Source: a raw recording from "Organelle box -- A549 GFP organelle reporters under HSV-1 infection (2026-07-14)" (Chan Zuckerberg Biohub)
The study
Live A549 human lung adenocarcinoma cells, each well carrying one GFP-tagged organelle marker, were left uninfected or infected with mCherry-tagged herpes simplex virus 1 (HSV-1) at MOI 3 and imaged on a spinning-disk confocal every 3 h.

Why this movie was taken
It is one of 16 uninfected control fields (wells A1, B1) for this marker, for comparison with 32 infected fields (wells C1, D1). It was not chosen for what it shows and may be uneventful. Four panels show one field: top left, GFP-tagged NCLN (endoplasmic reticulum marker), a maximum projection that may not span the cells' whole depth; top right, label-free phase, one plane; bottom left, the virus's mCherry channel, one plane (no virus was added here); bottom right, Hoechst (DNA), one plane. There are 7 frames, at 0 to 18 h after virus was added to the infected wells; 0.351 µm per pixel. Fluorescence is shown at fixed contrast with gamma 0.7, and the brightest parts can saturate. Bleaching, drift and focus are uncorrected. Cells can move, divide or detach unseen between frames. Fields of one well may overlap.

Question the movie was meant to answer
Without virus, what do the cells, their nuclei and the NCLN signal do over 18 h, as a baseline for the infected wells?

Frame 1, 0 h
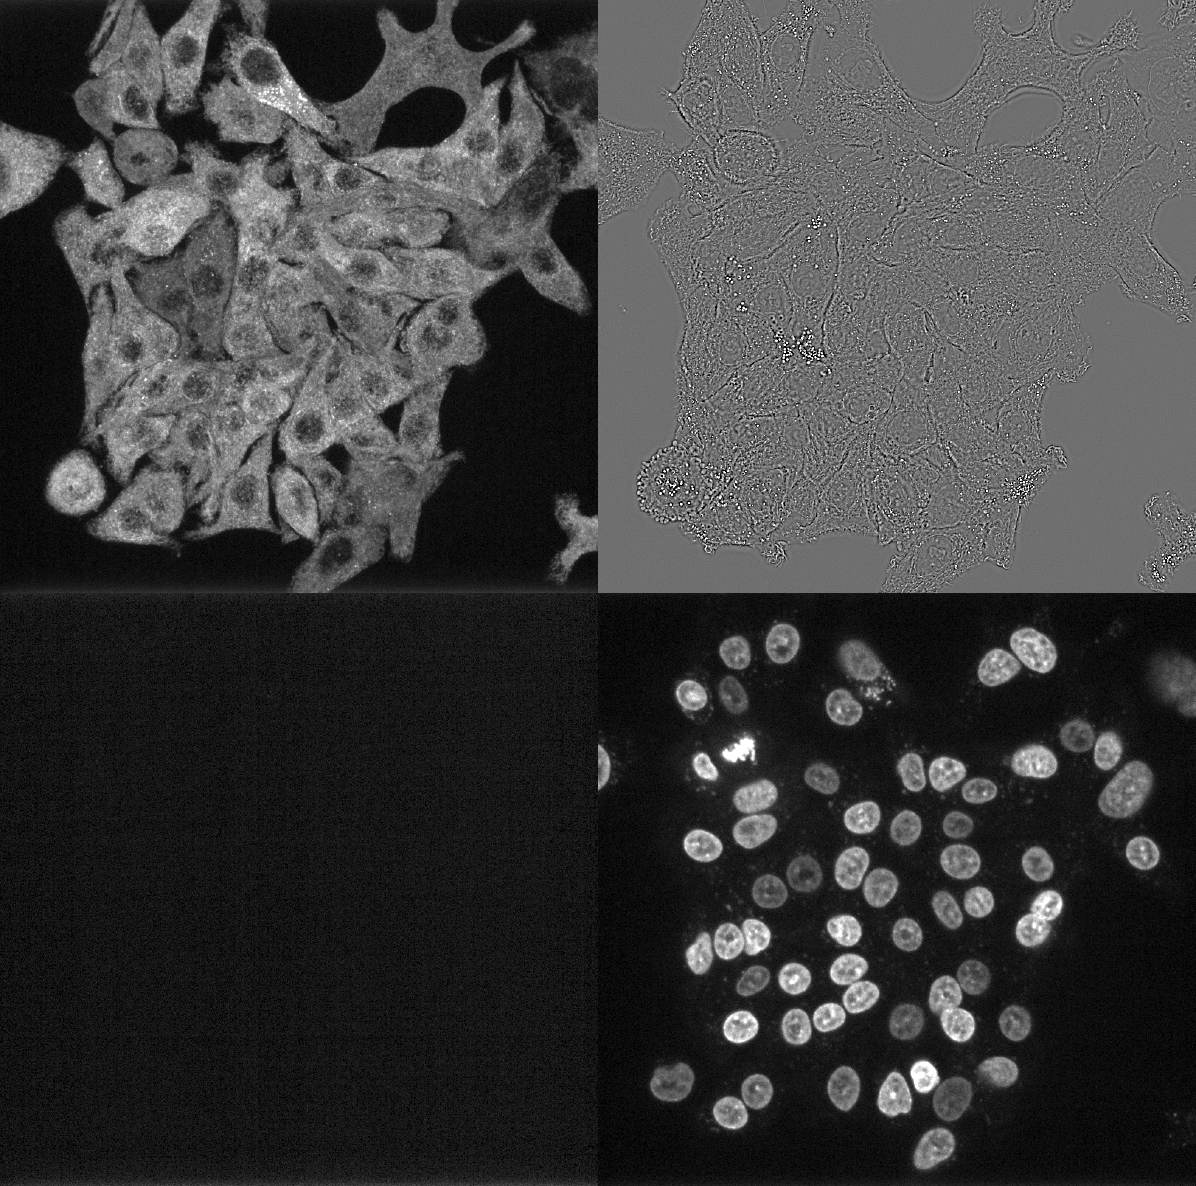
These A549 lung adenocarcinoma cells form an adherent epithelial island with open ground around it. Each carries GFP-tagged NCLN (nicalin), an ER membrane protein. Other work places it with NOMO and TMEM147 in a ribosome-bound translocon implicated in making multi-spanning membrane proteins (PMC7505659). HSV-1 replicates its DNA in the nucleus, leaves through the nuclear envelope and has its glycoproteins made at the ER, so infection could remodel both compartments. These uninfected cells show what growth and time alone do over 18 h, less than the roughly 24 h doubling reported for A549 (PMC7781920).

At the start the culture looks healthy and cycling. NCLN fills the cytoplasm as a fine, grainy network out to the cell edges, though its level differs from cell to cell. It is low over most nuclei, as expected for ER, but about a quarter show little or no void, mostly in bright or compact cells where ER above and below the nucleus probably adds to the projection. Most nuclei are smooth ovals with textured chromatin and dark areas, probably nucleoli. One rounded cell near the upper left of the island is in mitosis, its chromosomes condensed into an irregular bright mass about 13 µm long and its NCLN void reduced to a small patch among them. The rounded cell at the lower left edge has a beaded margin, probably blebs, and no NCLN void, yet keeps an intact nucleus, so neither rounding nor a missing void alone means division. One cell near the top has granules bright in both NCLN and Hoechst channels, possibly autofluorescent lysosomes or ingested debris. The mCherry channel is blank, as it should be without virus.

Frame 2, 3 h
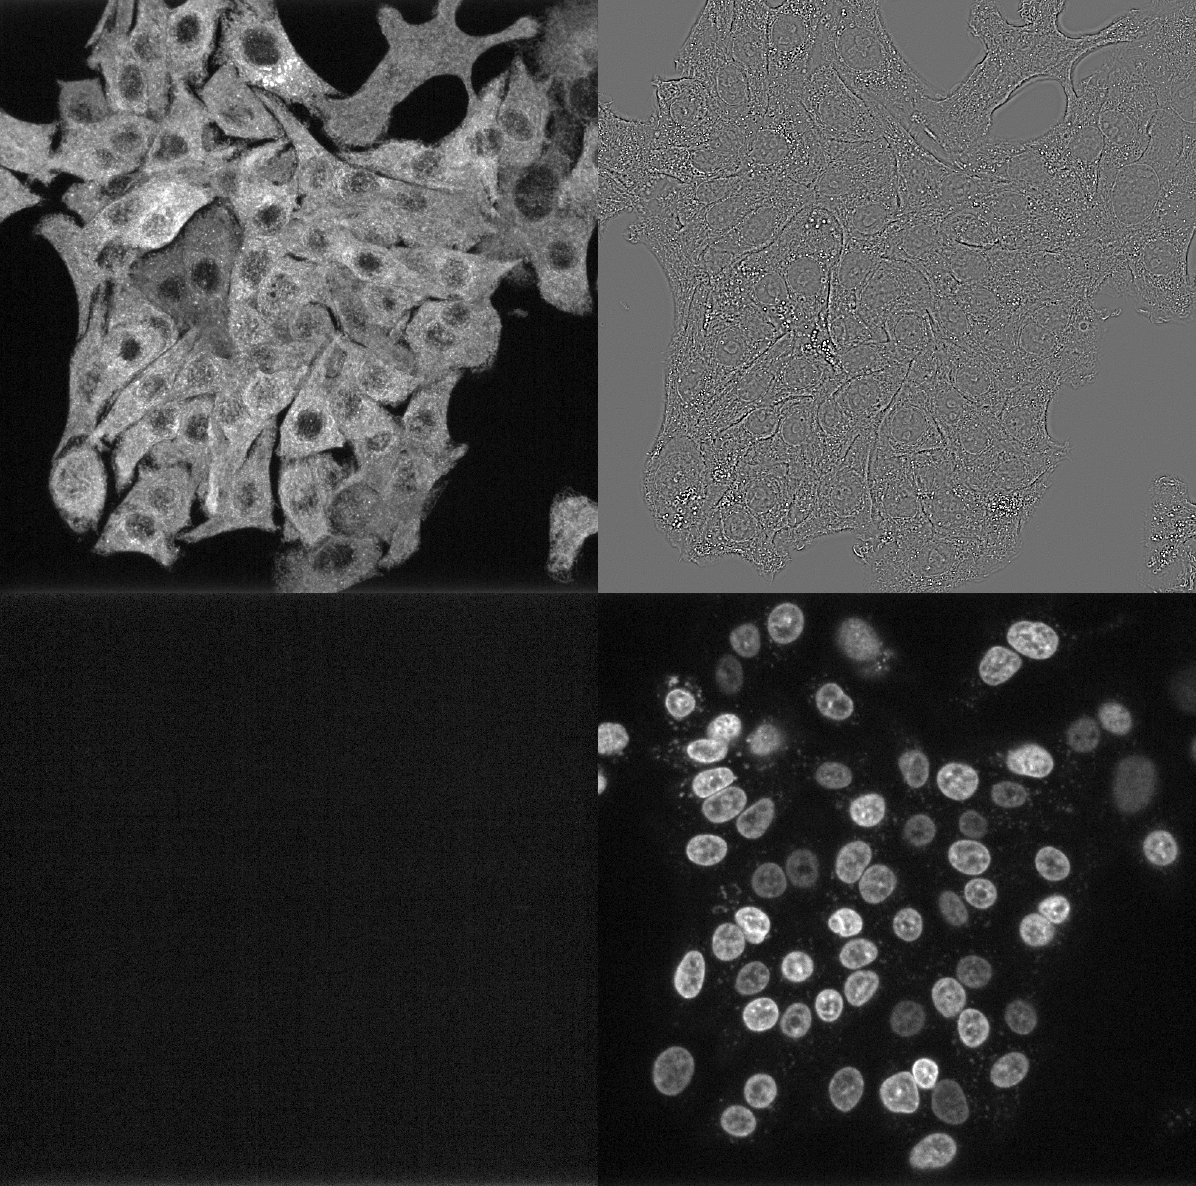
The mitotic cell has left mitosis. No condensed chromosome mass remains, and flattened cells with intact nuclei and NCLN-poor nuclear areas now occupy its site. Extra interphase nuclei crowd there, so it probably divided, its daughters re-forming nuclear envelopes from ER membrane and re-adhering. Cell movement at this spot and the 3 h gap prevent a firm daughter assignment. No other cell is clearly in mitosis now.

The rounded cell at the lower left edge has begun to spread, becoming elongated with a larger, smoother oval nucleus. Its NCLN looks dimmer, probably because the same ER is laid out in a thinner cell rather than because protein was lost. Cells at the upper left have also extended and closed much of the gap to their neighbours, consistent with normal motility.

Elsewhere NCLN keeps its grainy cytoplasmic network and cell-to-cell differences, and most nuclei keep their chromatin texture. The large right-hand nucleus is dimmer and blurred, which could be focus. mCherry stays blank.

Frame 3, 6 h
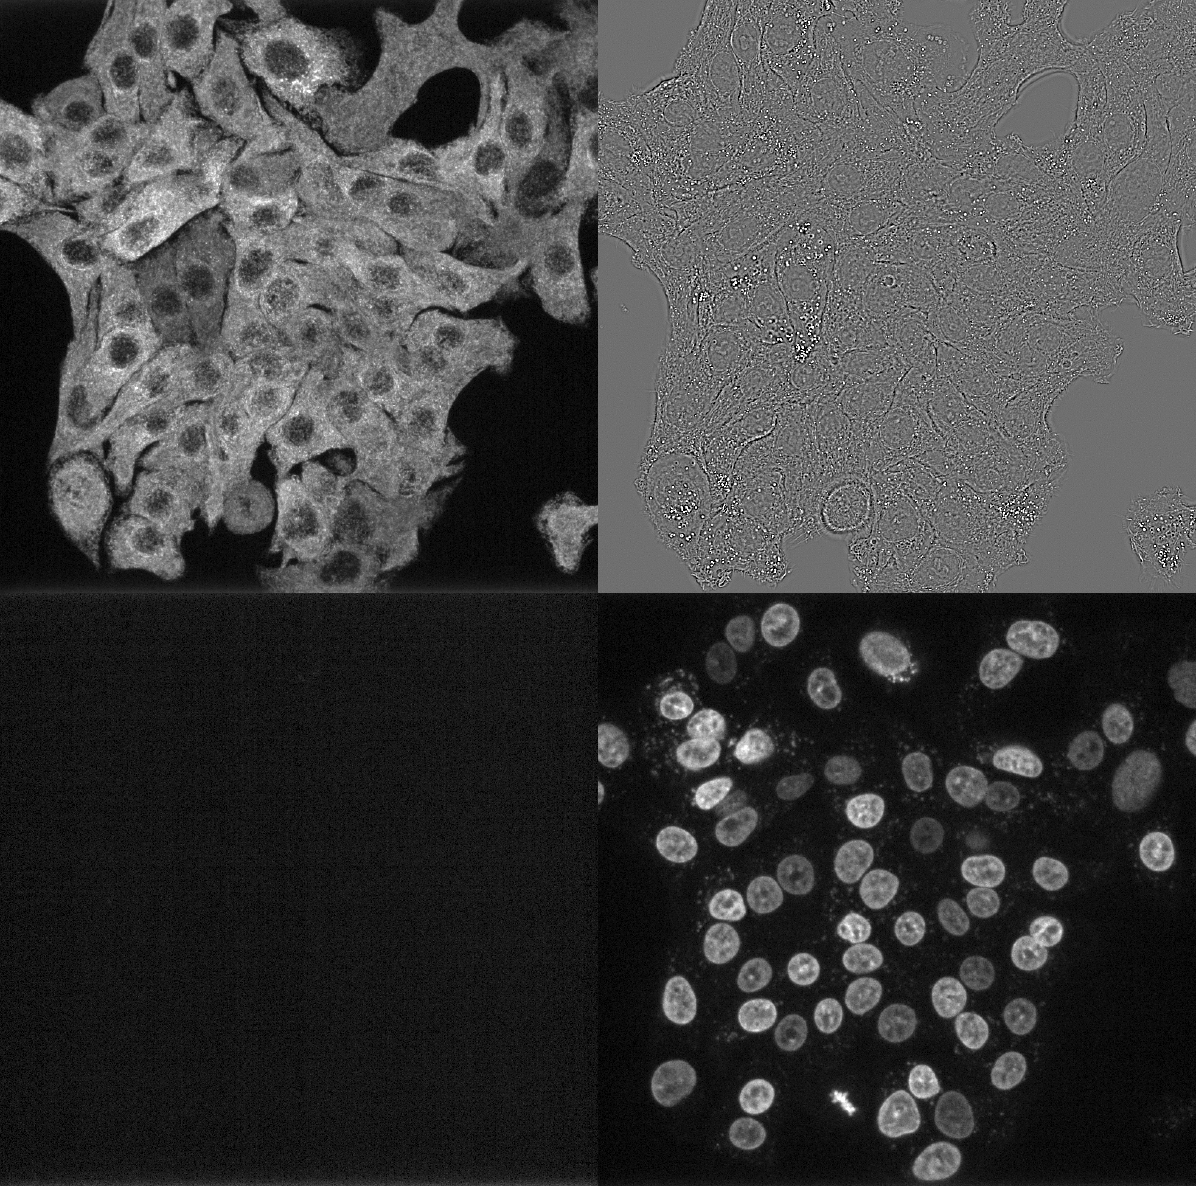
A cell near the lower edge of the island has entered mitosis. At 3 h it was flattened, with an oval interphase nucleus; now it is round, and its chromosomes form a compact bar, a metaphase plate seen nearly edge-on. Gaps have opened beside it where it pulled away from its neighbours, as expected when mitotic cells loosen adhesions and stiffen their cortex. NCLN fills the cell with no interphase-type nuclear void, which fits nuclear-envelope breakdown and its membranes merging with the ER. Alignment suggests a working spindle, so this uninfected population is still cycling.

Elsewhere the epithelium stays motile: the sheet-like cell at the top has broadened, and cells at the left have moved in. The NCLN-poor pair of nuclei beside the bright cell remains NCLN-poor, suggesting stable expression differences. The large right-hand nucleus is sharper, supporting focus as the cause of its earlier blur, but remains dim. Cytoplasmic Hoechst puncta are more evident, especially at the upper left, perhaps dye in lysosomes or a focus change. mCherry stays blank.

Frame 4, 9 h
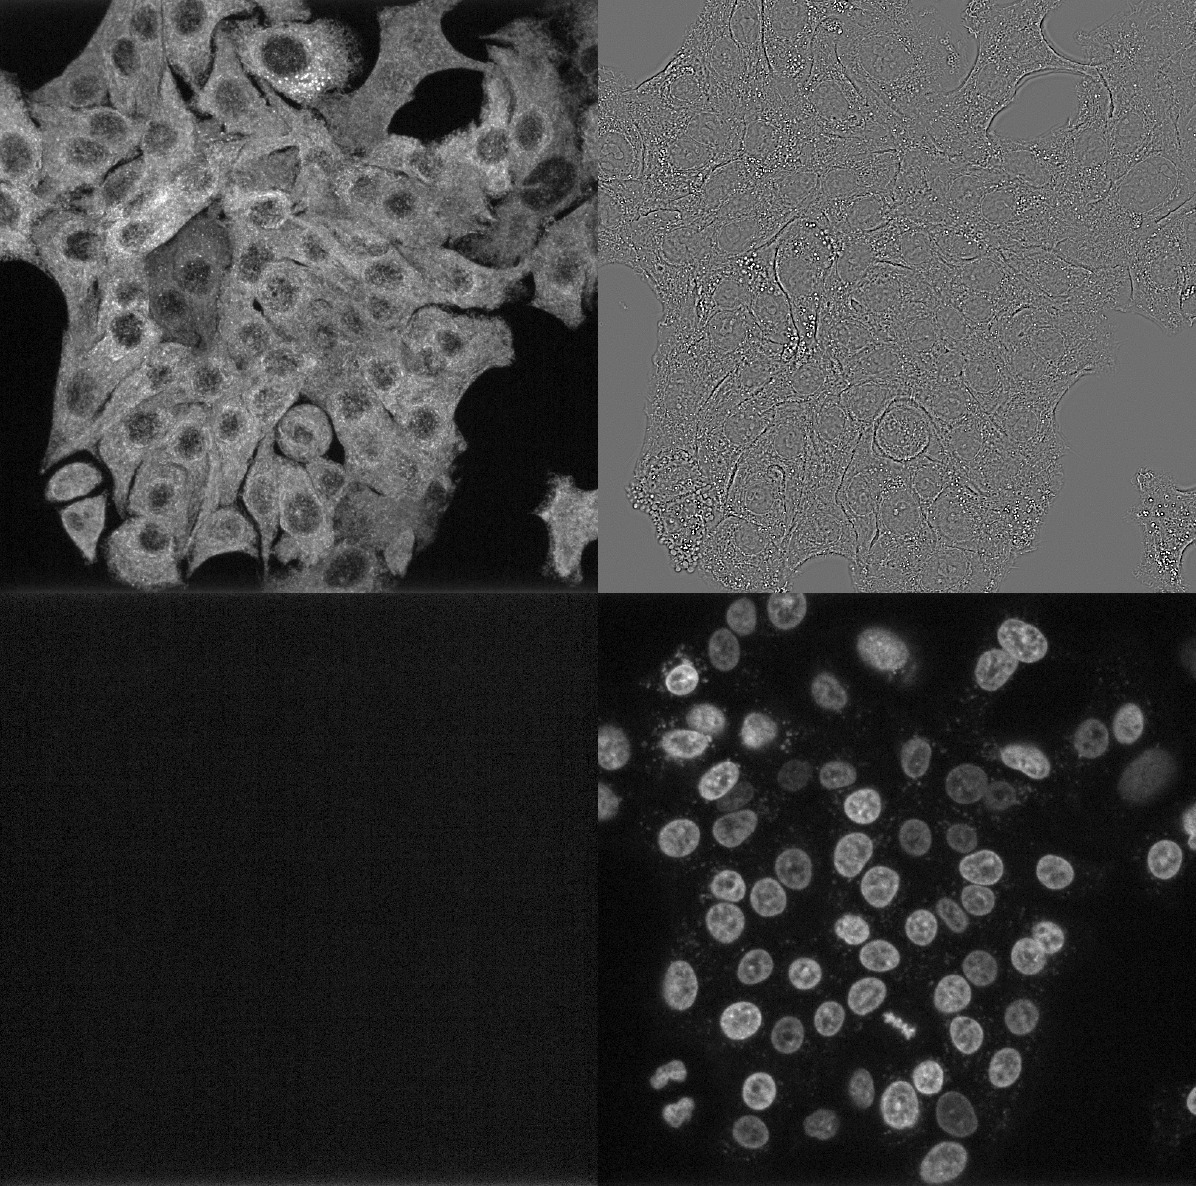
The control epithelium is still cycling: two cells have divided and a third has entered mitosis. The lower-left cell, which had one large nucleus at 6 h, is now two separate NCLN-filled daughters. Their small, dense, lobed nuclei, each less than half the mother's area, suggest late telophase or very early G1, before chromatin has fully decondensed. Beads crowd their outer margins in phase, beyond the NCLN-filled bodies, and are probably blebs or retracting edges without much ER. Blebbing is common around cytokinesis, but this cell carried similar beads at 0 h with an intact interphase nucleus, so they may reflect a weakly attached edge cell instead.

The 6 h metaphase cell has gone. Two additional interphase nuclei, one still irregular, lie in flattened cells around its site and are probably its daughters; their spreading would explain why the gaps there have narrowed to clefts.

Just above, a cell with a dim oval nucleus at 6 h has rounded up, its chromosomes aligned in a bar about 14 µm long. NCLN fills its periphery and interior without the usual nuclear void, as expected once the envelope has opened.

Elsewhere the ER network and expression differences persist. The large right-hand nucleus is blurred again, favouring focus. mCherry remains blank.

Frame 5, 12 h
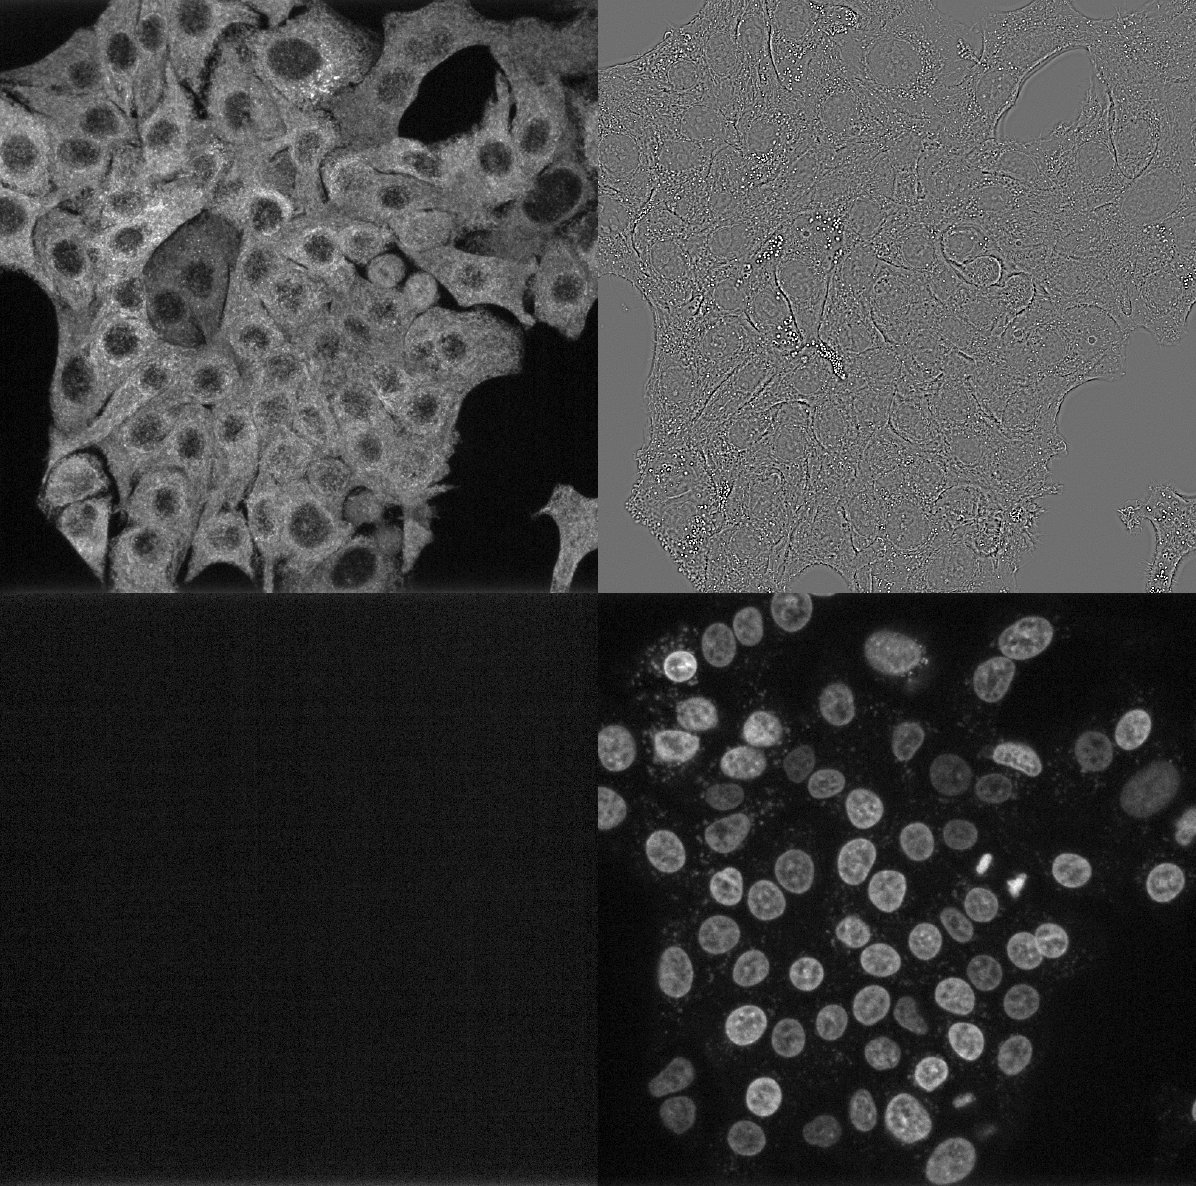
Two more cells are completing division, so this uninfected epithelium is still proliferating at 12 h. At the right of the island, one interphase nucleus has been replaced by two compact chromosome masses, each about 8 µm long, in adjacent small, rounded, NCLN-filled cells, consistent with telophase and cytokinesis. Near the lower edge, a dim nucleus has likewise given way to two short, separated chromatin bars, the fainter probably out of the focal plane. These rounded daughters are NCLN-dim, like their apparent parent, suggesting that they inherited its low expression.

The 9 h metaphase cell has probably divided: two nuclei, one still curved and irregular, now lie in flattened cells at its site. The lower-left daughters' nuclei have grown about 1.5-fold and become smoother and dimmer as chromatin decondenses, so nuclear rebuilding is well advanced within 3 h. Their re-spreading is unequal: the lower one flattens and shows a clear NCLN void, while the upper one still has NCLN across its nucleus. Both keep beaded outer margins.

Interphase cells keep their ER texture and expression differences. A boundary runs between the two NCLN-poor nuclei in phase, so they are probably neighbouring cells rather than one binucleate cell. mCherry stays blank.

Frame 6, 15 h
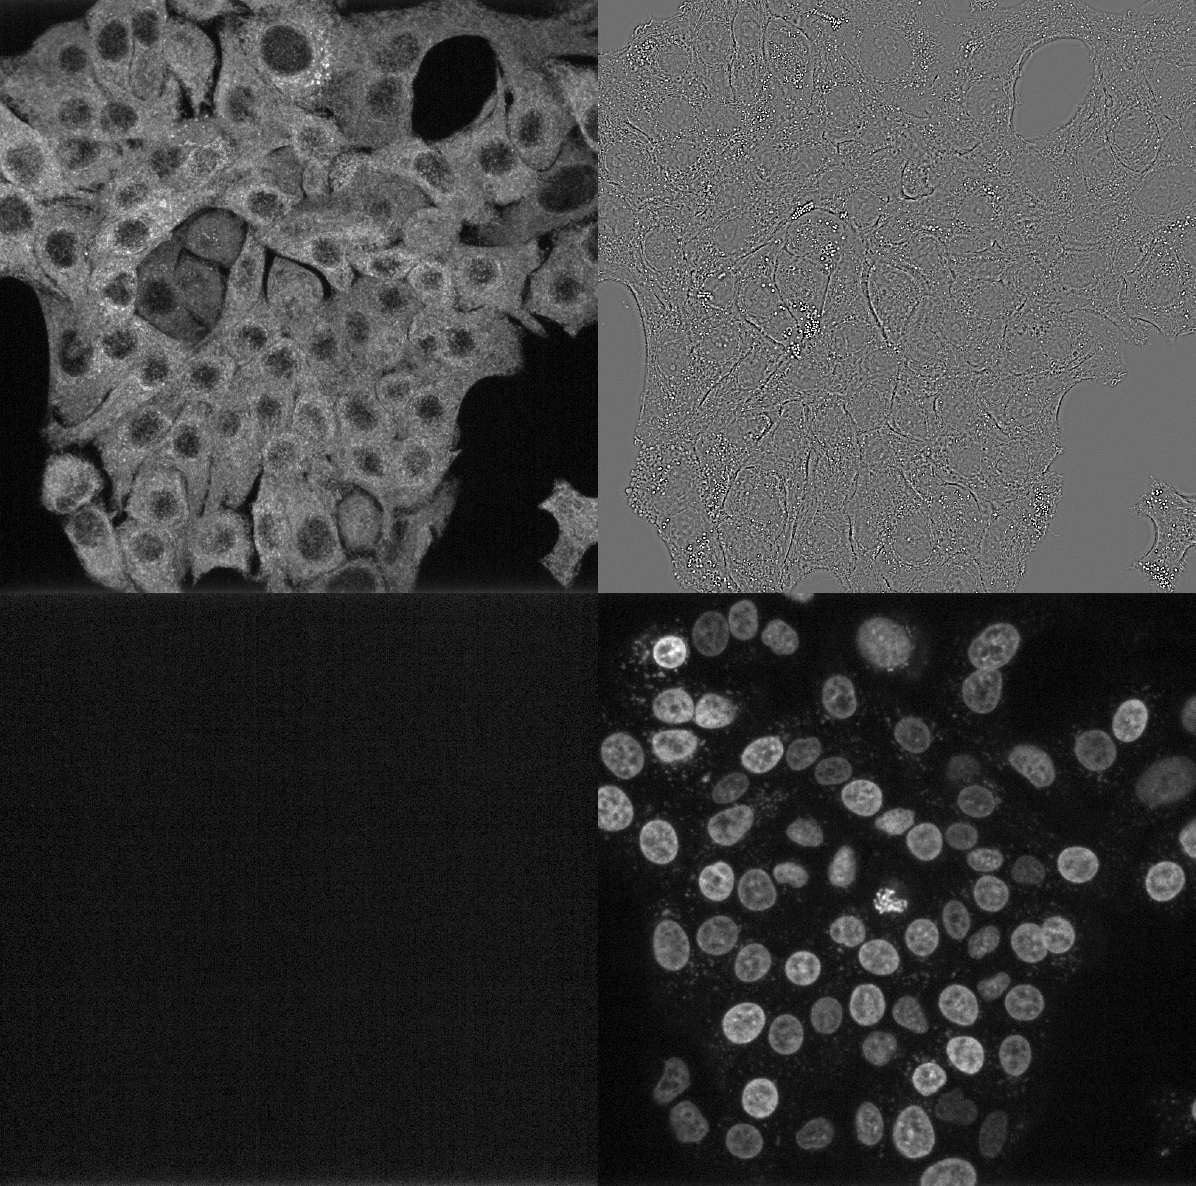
Division continues, with at least three probable cycles completed since 12 h and one cell now entering mitosis. In that cell, mid-island, a smooth nucleus has become a tangle of condensed chromosomes not yet aligned, as in prometaphase. NCLN fills the rounded cell without a nuclear void, and gaps have opened beside it.

The NCLN-poor pair is now three cells. One nucleus has been replaced by two small, irregular ones in separate NCLN-poor cells, while the other stayed in interphase. The daughters' low NCLN again suggests inherited expression, and ER still covers their new nuclei although the chromatin has decondensed. Single nuclei just above the prometaphase cell and toward the right edge have probably also given way to pairs, their mitoses falling between frames.

Both 12 h telophase pairs have rebuilt interphase nuclei, but at different paces. The right-hand pair is oval, with NCLN voids returning as the cells re-spread. In the lower-edge pair one nucleus is elongated and the other lobed, the lobed one in a rounded cell with no void yet. A lower-left daughter also stays rounded and beaded, with an intact nucleus and only a partial void, so this is not mitosis. ER texture is otherwise unchanged and mCherry stays blank.

